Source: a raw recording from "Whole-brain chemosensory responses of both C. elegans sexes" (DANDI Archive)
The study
Adult C. elegans hermaphrodites and males (NeuroPAL strain with GCaMP6s in all neuronal nuclei) are held in the U-shaped trap of a microfluidic chip. Food, pheromone, odour, salt, osmotic and toxic cues flow past the nose in random order, each for 15 s followed by 45 s of buffer, to compare responses across the brain between the sexes.

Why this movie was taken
It is one recording of many, not chosen for what it shows, and may be uneventful. An adult male receives 10 mM copper sulfate (toxic cue) from 15.0 to 30.1 s, its first presentation in the recording; buffer flows before and after. Left panel: whole field, head on the left (nose up), tail on the right, mid-body out of view; green is GCaMP6s (brighter means more calcium), magenta a calcium-insensitive red marker of neuronal nuclei. Right panel: the same head enlarged 2x, GCaMP6s alone in gray. Small specks along the body can be gut autofluorescence. 160 frames, about 0.38 s apart, 0 to 59.77 s; 0.4 µm per pixel in the left panel. Each frame is a maximum projection of 23 smoothed planes, so nuclei at different depths can overlap. Contrast is fixed; motion and bleaching are uncorrected; the picture may be rotated or mirrored.

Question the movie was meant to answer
Does calcium in head or tail neuronal nuclei change around copper sulfate delivery or removal, and if so where, when and in which direction?

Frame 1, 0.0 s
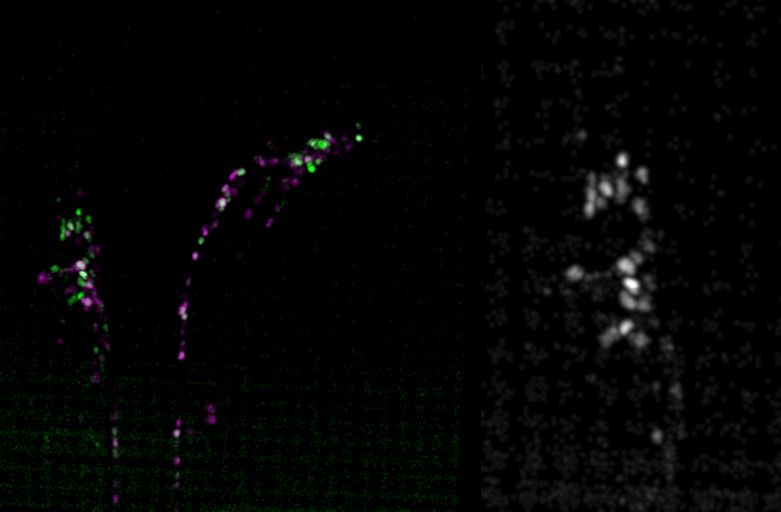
The nervous system of this adult male is seen through its neuronal nuclei, where GCaMP6s reports the calcium that follows neuronal activity. In the head, a forward group, probably the anterior ganglion, is separated from denser clusters behind it by a gap where the nerve ring neuropil probably lies. Motor neuron nuclei of the ventral cord string out toward the mid-body. The tail ganglia are extensive, as expected in males, whose tails carry most of the sex-specific neurons, including those serving mating.

Copper is a repellent. In earlier work, mainly on hermaphrodites, ciliated amphid neurons, notably ASH and also ADL and ASE, detect it at the nose, and ASH drives backward-command interneurons such as AVA. The experiment asks whether 10 mM copper recruits such a pathway here, and whether its effects reach the tail.

The animal is now in buffer, 15 s before copper, so this is a baseline. Calcium signal is uneven: a few nuclei in the middle head cluster outshine their neighbours, and several tail nuclei, including one near the tip, are bright, while many cord nuclei show mainly the red marker. A single frame cannot separate ongoing activity from differences in GCaMP expression, and these cells cannot be named from position alone.

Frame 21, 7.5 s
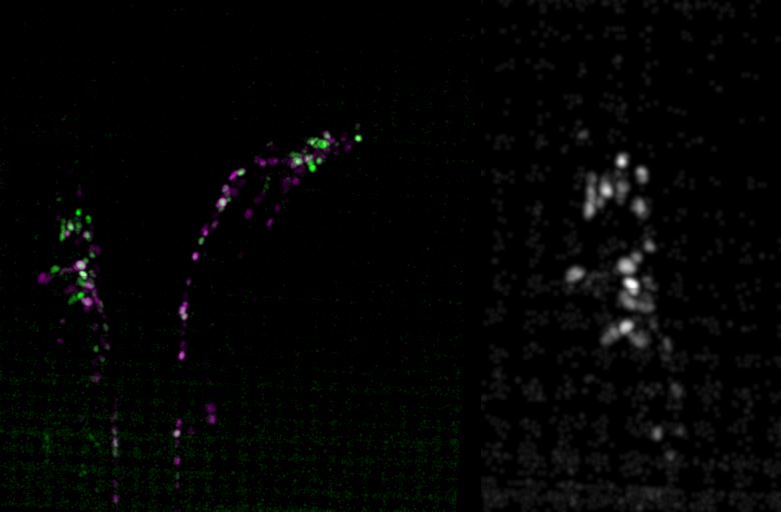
The male's head stays at a steady baseline in buffer, but the rear of its body is moving, so the tail is less quiet. In the posterior ventral cord, just ahead of the main tail ganglia, one nucleus roughly doubles its GCaMP6s signal from about 2.5 to 6 s and then falls back. Its calcium-insensitive red marker rises and falls with it, and two nuclei nearby that carry mainly that marker vanish from 3.4 to at least 5.3 s. Calcium cannot explain that, so the posterior body is probably rolling or flexing, which carries some nuclei into view and others out.

In the head the same nuclei remain brightest: the dominant one in the middle cluster, several in the anterior group, and in the tail the one near the tip. The dim anterior cord nuclei vary from frame to frame without a trend. This steadiness suggests that much of the contrast between cells reflects GCaMP6s level or resting calcium, although a tonically active neuron would also look constant. In other whole-brain recordings of restrained worms, command and motor neurons often switch together between states lasting many seconds; no such switch is evident here, though the window is short.

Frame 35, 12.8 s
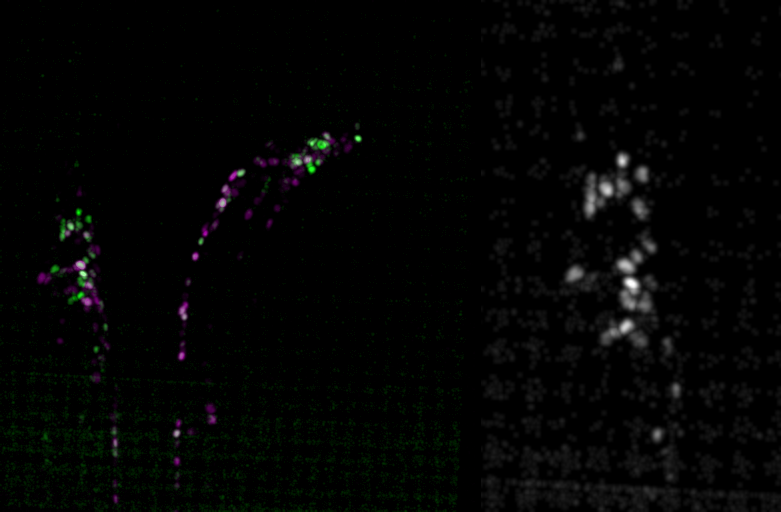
The male's nervous system remains without a network-wide calcium switch in buffer, with copper still about 2 s away. The dominant nucleus of the middle head cluster, the anterior group and the tail-tip neuron hold their relative levels. A dim anterior cord nucleus looks somewhat brighter now, but it has brightened and faded by similar amounts over these few seconds, so this is probably measurement noise rather than motor neuron activity.

One slow change is real: the dim nucleus behind the bright rear-cluster cell has lost about a fifth of its GCaMP6s signal since the first seconds. It began before any copper, so copper cannot be the cause. A fall in calcium or a slow change of depth are both possible. In the posterior cord, the nucleus that brightened earlier stays low from about 7 s and starts to rise again at 12.8 s, with its red marker climbing too, which again fits body movement.

This sets a useful standard for copper: a convincing sensory response should persist over several frames, start soon after the stimulus reaches the nose, and not be shared by the red marker.

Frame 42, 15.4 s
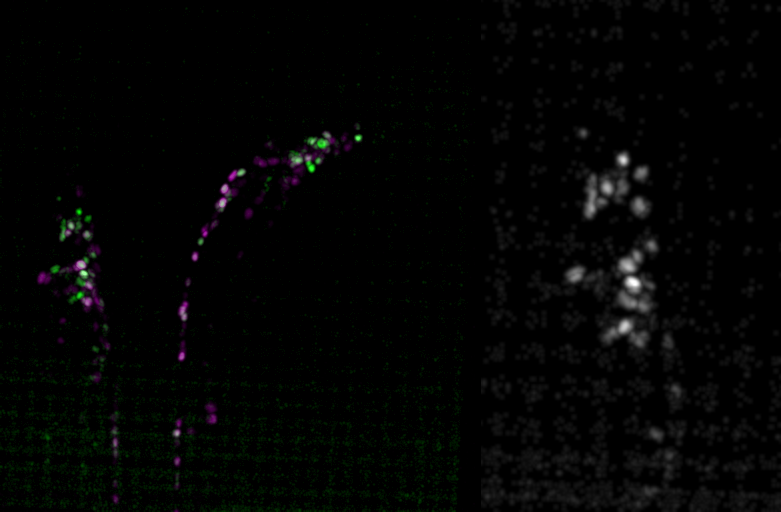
Copper has been switched on only about 0.4 s before this frame, and no nucleus yet shows a clear calcium response, but the whole body has just been jolted. Head and tail change more between this frame and the last than between any earlier pair, although the displacement is only about a tenth of a micrometre. The likely cause is the switch in flow; a startle contraction is also possible.

The dominant nucleus of the middle head cluster, its neighbours and the tail-tip neuron keep their baseline calcium signal. One nucleus at the rear of the anterior group looks slightly fuller, but this began before copper. In the posterior cord, the nucleus ahead of the tail ganglia is again about twice as bright as at 11 s. It reached that level by about 14 s, before copper, its red marker rose with it, and the two marker-only nuclei nearby have vanished again, so posterior body movement explains it better than a tail response.

Silence this early does not mean copper goes undetected. The solution must reach the nose, sensory cilia must depolarize the neuron, and calcium must rise in the nucleus, where GCaMP6s reports it with a further lag. The next few seconds are the real test.

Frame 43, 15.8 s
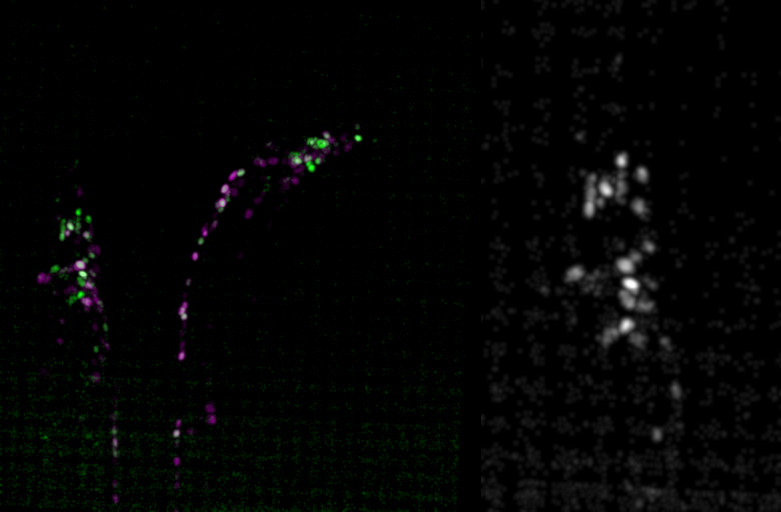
The male's nervous system still gives no convincing calcium response about 0.8 s into copper, but the jolt that came with the switch continues. The change from the last frame is the largest so far, and the head settles roughly 0.1 µm to one side of its earlier position while the tail shifts as well. In another worm switched only from buffer to buffer, a weaker jolt and a similar sideways shift came at the same time. The nudge is therefore probably mechanical, from the flow change, and is not evidence that copper was sensed. A small startle contraction cannot be excluded.

The dominant nucleus of the middle head cluster and its neighbours keep roughly their earlier GCaMP6s levels, as does the tail-tip nucleus. The bright nucleus at the rear of that cluster looks slightly stronger and more compact, but a single-frame gain this small, during a jolt, is weak evidence. The posterior cord nucleus ahead of the tail ganglia stays bright, as it was before copper. The rear-cluster nucleus is worth following: a real response should keep climbing.

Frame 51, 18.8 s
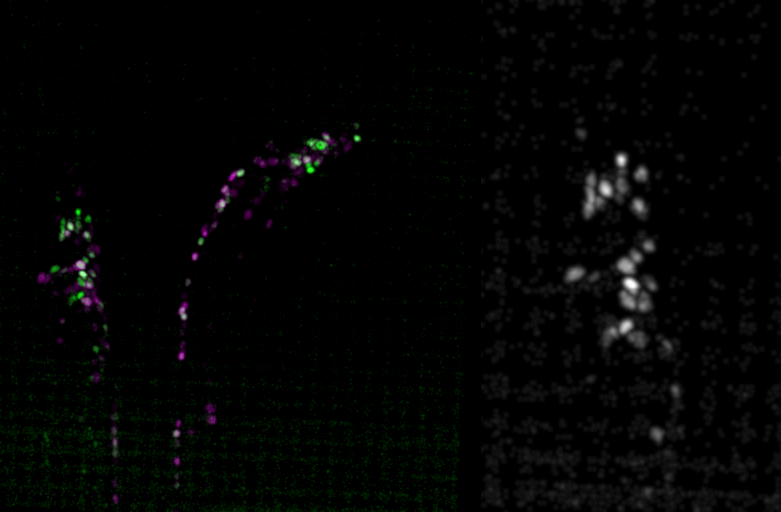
Nearly 4 s into copper, the male's nervous system still shows no clear calcium response in head or tail. The bright nucleus at the rear of the middle head cluster did not keep climbing, so its small gain at 15.8 s was probably flicker or part of the jolt. The dominant nucleus and the anterior group hold their levels. The head stays where the switch left it, with no sign of continued struggling.

In the posterior cord, the nucleus that was bright as copper arrived has fallen back by about half since 17 s. Its red marker falls too and one of the marker-only nuclei beside it reappears, so the posterior body has moved back rather than a neuron being inhibited by copper. A dim anterior cord nucleus is within its earlier range, and a small nucleus beside the dominant one stands out more in this frame only.

In hermaphrodites, ASH typically responds to strong copper within seconds, so a large response in a well-separated nucleus now looks less likely. A weak response in a dim or overlapped sensory nucleus, or late arrival of copper at the nose, remains possible. No network-wide switch suggesting a command-state change is visible.

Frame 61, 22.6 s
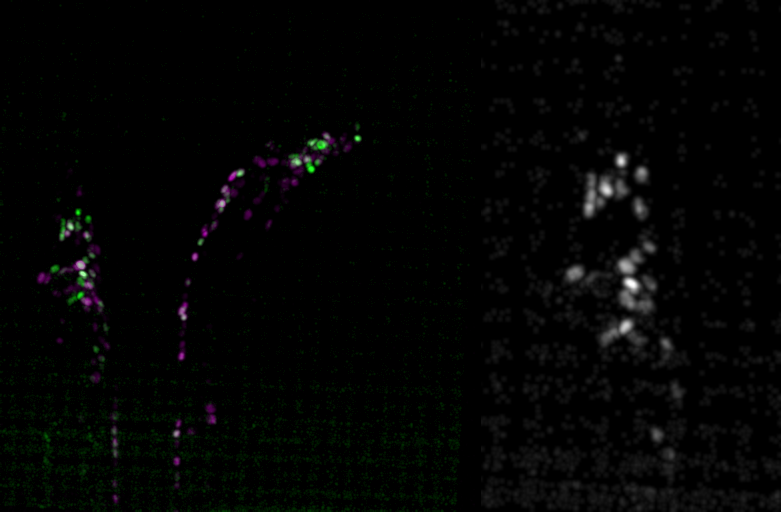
Halfway through the copper pulse, about 7.6 s after onset, no head or tail nucleus shows a calcium change that can be tied to copper. The dominant nucleus of the middle head cluster, the anterior group and the tail-tip nucleus keep their GCaMP6s levels, although the centres of the dominant nucleus and of two tail nuclei are at the top of the display range, which could hide a modest rise.

Two slow head trends continue. The dim nucleus behind the bright rear-cluster cell has now lost about a third of its early signal. Its red marker has fallen as well, and the decline began before copper, so a slow roll or tilt of the head, carrying this nucleus away from view, explains it better than inhibition. The small nucleus beside the dominant one is slowly becoming clearer, and its red marker is rising too, which fits the same tilt. The bright nucleus just ahead of the dominant one is also down by about a sixth from its baseline; it too was falling before copper, and its red marker is saturated, so calcium and movement cannot be separated there.

Slow indicator kinetics now hardly explain the silence. The lack of coordinated change gives no sign that command or motor circuits have switched state.

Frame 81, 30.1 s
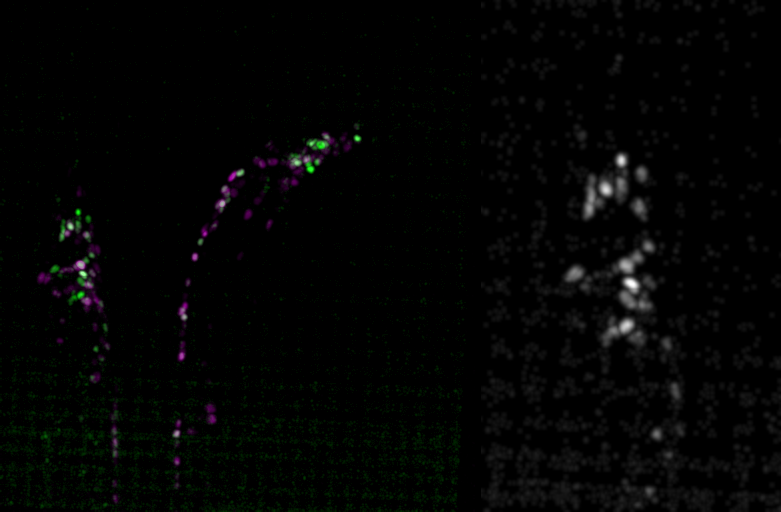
The male reaches the end of its first copper pulse, about 15 s of exposure, without a calcium response in head or tail that can be separated from movement. The dominant nucleus of the middle head cluster, the bright rear-cluster nucleus and the tail-tip nucleus keep their GCaMP6s signal.

The dim nucleus behind the rear-cluster cell has not recovered; it flickers around roughly two thirds of its early level while its red marker stays low. In the rear of the head, a pair of nuclei that was almost invisible at the start is emerging, mainly in the red marker. One set of nuclei fading while another appears, in a marker that ignores calcium, means that the head is slowly turning or tilting. In the anterior group, one nucleus looks longer and fuller, and its red marker has roughly doubled since the start, so this is also displacement.

The posterior cord nucleus ahead of the tail ganglia brightened again from about 24 to 28 s, with its red marker, and a marker-only nucleus beside it disappeared over the same seconds. This is its third such episode, about 11 s after the last, and the first came in buffer, so copper does not drive the movement.

A slow, strong build-up during copper now looks unlikely, though weak or hidden sensory responses remain possible. Removal is the next test.

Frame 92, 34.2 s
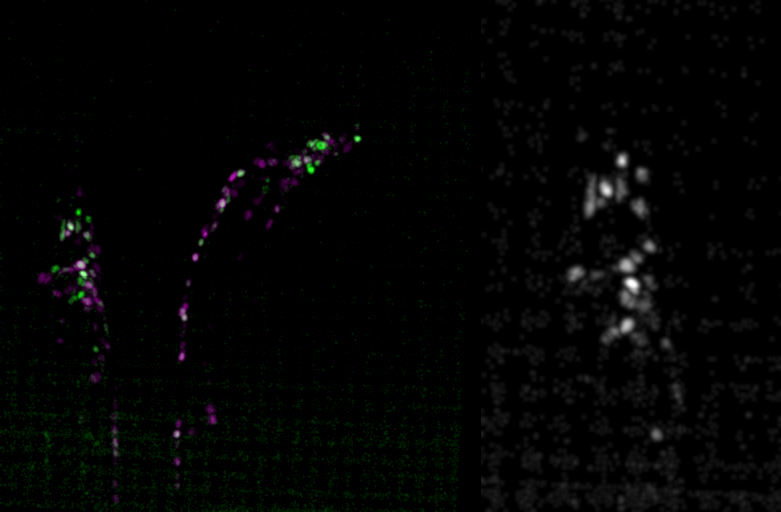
The male's nervous system shows no clear off-response in the first 4 s after copper gives way to buffer. The dominant nucleus of the middle head cluster, the bright rear-cluster nucleus and the tail-tip nucleus keep about the same GCaMP6s signal. The delivery system did act: between 30.1 and 30.8 s the head moved back across the sideways distance it had shifted when copper began, less than 0.1 µm. A head switched only between buffers in another recording moved back in the same way, so this reports the flow change, not sensation.

A dim anterior cord nucleus looks fainter and more drawn out than at 30.1 s, but it was still distinct until about 33.5 s, so this is probably flicker rather than a motor neuron falling silent. In the posterior cord, the nucleus that has brightened repeatedly is now at its dimmest in both GCaMP6s and the calcium-insensitive red marker, while nearby nuclei carrying mainly that marker are distinct again. Calcium cannot explain the latter, so the posterior body has probably moved to the opposite end of its excursion.

A prompt, strong response to copper removal in a well-separated nucleus now looks unlikely. A slower, weak or hidden one remains possible, including if buffer takes time to clear copper from the nose. In earlier work the ASH off-response is minor compared with its on-response (PMC10050701).

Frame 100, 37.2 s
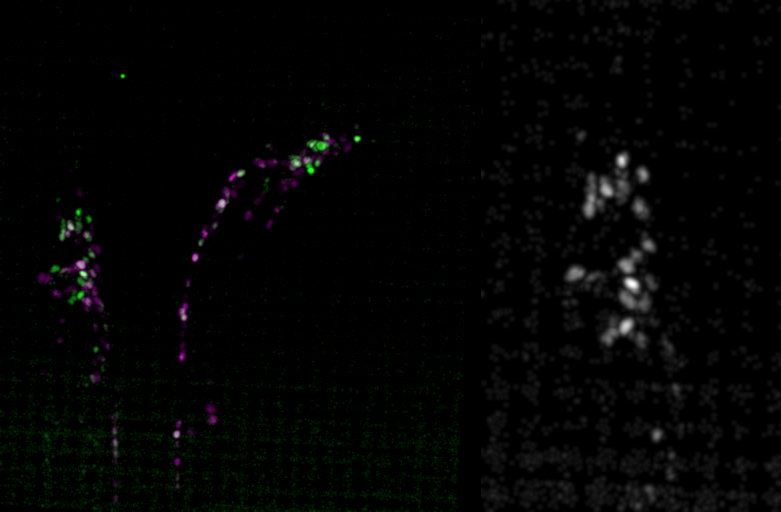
The male's posterior ventral cord brightens 4 to 7 s after copper removal, but probably because the body moves. A bright nucleus ahead of the main tail ganglia gains roughly 40% in GCaMP6s, and a nucleus farther forward along the cord rises by half or more from its low level at removal. It is tempting to read this as an off-response, because in other work the tail phasmid neurons PHA and PHB lose calcium in copper and gain it on removal (PMC5307315). Here, however, the calcium-insensitive red marker rises over the same seconds where it is not saturated, in the forward nucleus and in others along the cord. Shared brightening of both markers points to a stretch of body shifting in depth, and a smaller calcium rise underneath cannot be excluded.

The head shows no delayed off-response. The dominant nucleus of the middle cluster and the bright rear-cluster nucleus hold their signals, as does the tail-tip nucleus. The brightest nucleus of the anterior group looks weaker than at 34.2 s, but it varies between frames without a clean decay. Two dim anterior cord nuclei become fainter and more drawn out, within their earlier flicker. The bright speck ahead of the nose lies outside the body and appears in this frame only, so it is not a neuron.

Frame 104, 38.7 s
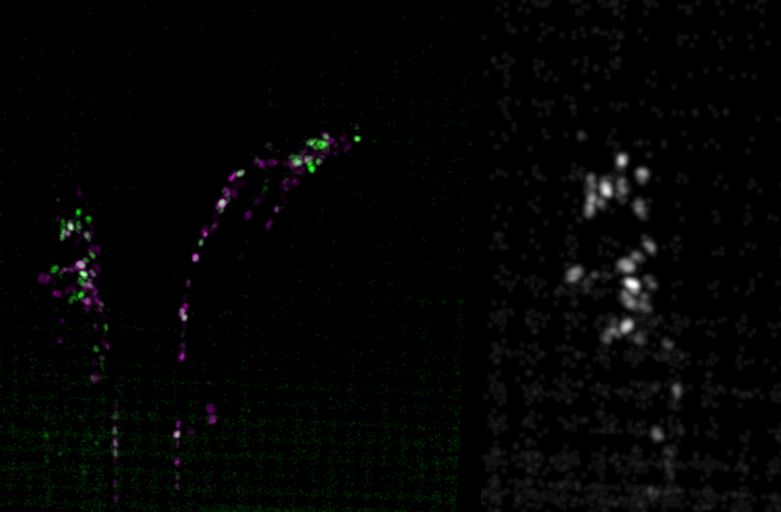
The male's head circuits remain in their steady state 8.6 s after copper removal, while the posterior cord is at or near the peak of its brightening. The bright nucleus ahead of the tail ganglia and the nucleus farther forward along the cord are both well above their levels at copper removal, and the red marker is still high in the forward one, so displacement of this part of the body remains the better explanation.

Near the head, one dim anterior cord nucleus, faint and drawn out at 37.2 s, becomes a compact spot by 38.7 s. Nearly all of the gain comes in this last frame, and the same nucleus reached similar single-frame peaks before copper, so it does not yet qualify as a calcium transient in a motor neuron. A neighbouring cord nucleus becomes more compact without clearly brightening, and the brightest anterior-group nucleus regains some signal, so its weakening at 37.2 s was probably fluctuation.

The dominant middle-cluster nucleus and the tail-tip nucleus hold roughly steady, giving no sign of a network-wide switch. A real transient in the anterior cord neuron should persist or decay smoothly over the next seconds.

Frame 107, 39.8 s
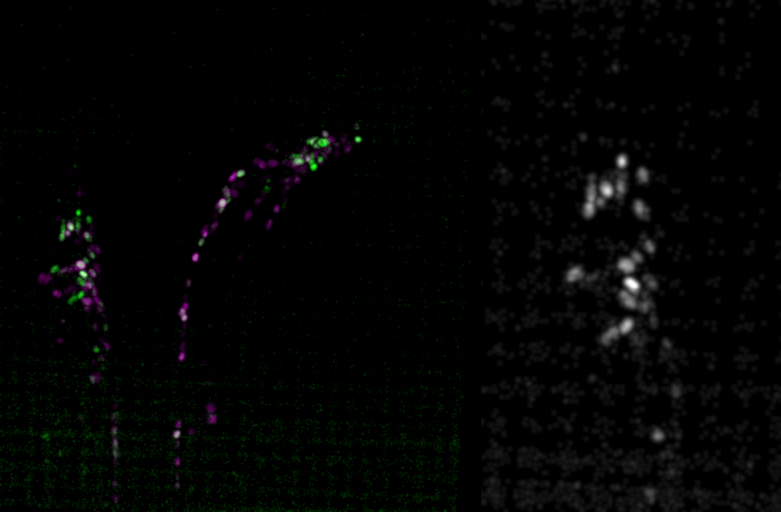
The anterior cord neuron flagged at 38.7 s does not sustain its rise, so it probably was not undergoing a true calcium transient. Its GCaMP6s signal drops to a faint, drawn-out shape by 39.1 s, within one frame, and stays weak through 39.8 s. GCaMP6s normally takes a second or more to decay, so a fall this abrupt fits flicker or a small shift in depth better than a motor neuron falling silent. The cord nucleus just ahead of it fades and elongates over the same frames, which also suggests slight tissue movement, though shared activity cannot be excluded. The more compact cord nucleus behind them persists.

In the posterior cord, the bright nucleus ahead of the tail ganglia has begun to dim from its peak but remains above its level at copper removal. The nucleus farther forward still has a high red-marker signal, so the body there has probably not yet returned to its earlier position.

The rear-cluster nucleus ends slightly weaker, but the change is small. The dominant middle-cluster nucleus, anterior group and tail-tip nucleus otherwise hold their levels. Nearly 10 s after copper removal, no off-response separable from movement and no network-wide switch has appeared.

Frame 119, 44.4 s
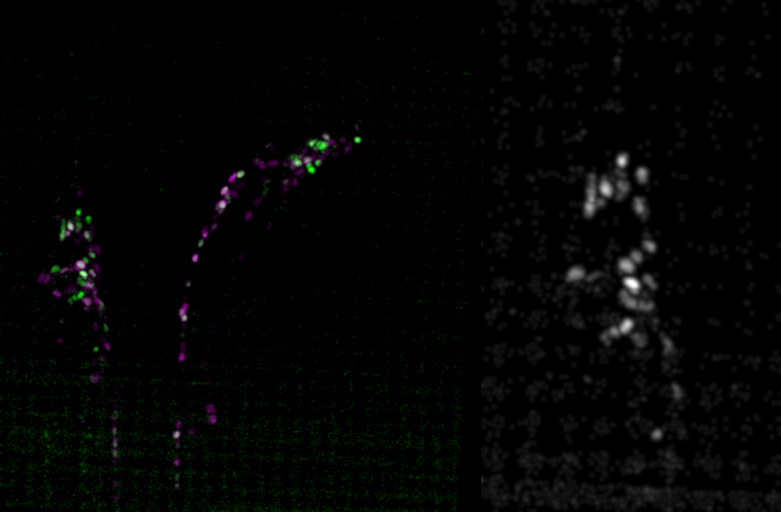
The male's posterior cord returns toward its earlier level by 14 s after copper removal, and the head still shows no off-response. The cord nuclei that brightened after removal have lost most of their gain, and the red marker has fallen back with them where it can be judged, which fits a body segment that moved and returned. As they fade, the nucleus nearer the tail ganglia that was bright before and during copper brightens again from about 43 s, with its red marker, and marker-only nuclei beside it vanish by 44.4 s. Calcium cannot explain their fading; the posterior body has swung back to the position it held at copper onset. Several bright tail nuclei also separate differently around 40 to 43 s, so GCaMP6s differences there are weak evidence of activity.

In the head, the dominant middle-cluster nucleus, the anterior group and the tail-tip nucleus hold their signals apart from a slow overall dimming that fits bleaching. The dim nucleus behind the rear-cluster cell looks distinct in some frames but stays, on average, near half its early level. The first anterior cord nucleus remains drawn out and variable, with no smooth transient.

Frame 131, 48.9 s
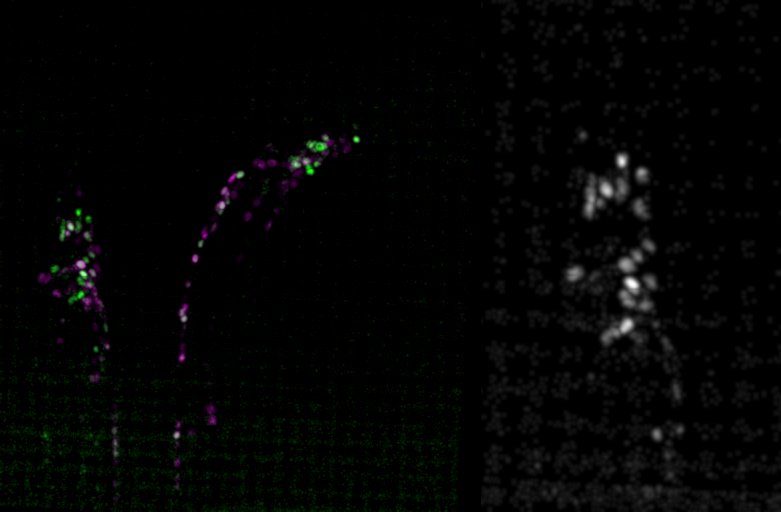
The male's nervous system shows no calcium response in almost 19 s of buffer after copper. The dominant middle-cluster nucleus, the bright rear-cluster nucleus and the anterior group hold their GCaMP6s signals.

The dim nucleus behind the rear-cluster cell flickers around somewhat less than half of its early level, with no building response; its red marker remains low, so it has stayed displaced rather than been silenced. The small nucleus beside the dominant one is clearer than in earlier seconds, but its red marker has increased even more, so the slow turning of the head still explains the gain. A small nucleus beside the compact cord nucleus farther back is clearer at 46.6 s and 48.9 s but weaker between, while its red marker is raised throughout, so this gives no clear evidence of motor neuron activation.

In the posterior cord, the nucleus ahead of the tail ganglia dims again by about 48 s in both markers, and the marker-only nuclei that had vanished at 44.4 s are back by 48.9 s. The altered outlines of GCaMP6s-bright nuclei nearby, and the slightly smaller tail-tip nucleus, therefore need not reflect calcium.

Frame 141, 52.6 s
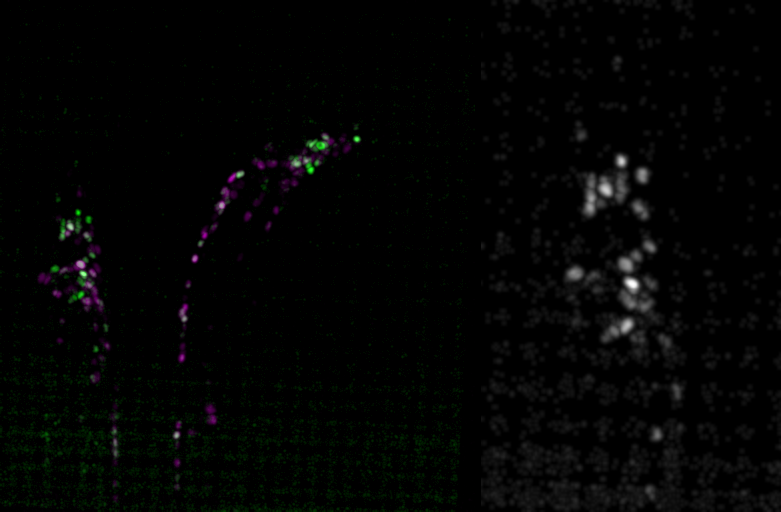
The male's nervous system shows no coordinated calcium change more than 22 s after copper removal. The dominant middle-cluster nucleus, the bright rear-cluster nucleus, the anterior group and the tail-tip nucleus keep roughly their earlier GCaMP6s signals.

The small neuron beside the dominant nucleus looks fullest at 50.7 s, weakens by 51.5 s, partly returns, and ends dimmer. Around this flicker its average is now over one and a half times its baseline, a real and sustained gain. Its calcium-insensitive red marker has risen more than twofold over the same time, so the neuron has probably moved into clearer view rather than become active. The dim nucleus behind the rear-cluster cell shows the opposite: GCaMP6s below half and the red marker down to roughly three fifths. Along the cord, the small nucleus beside the compact one is lost from 50.7 s onward, as its red marker also eases, while the compact one persists, so motor neuron silencing is not established.

With the same neurons dominating as before copper, a late command-state switch looks increasingly unlikely, though weak activity in hidden or dim cells remains possible.

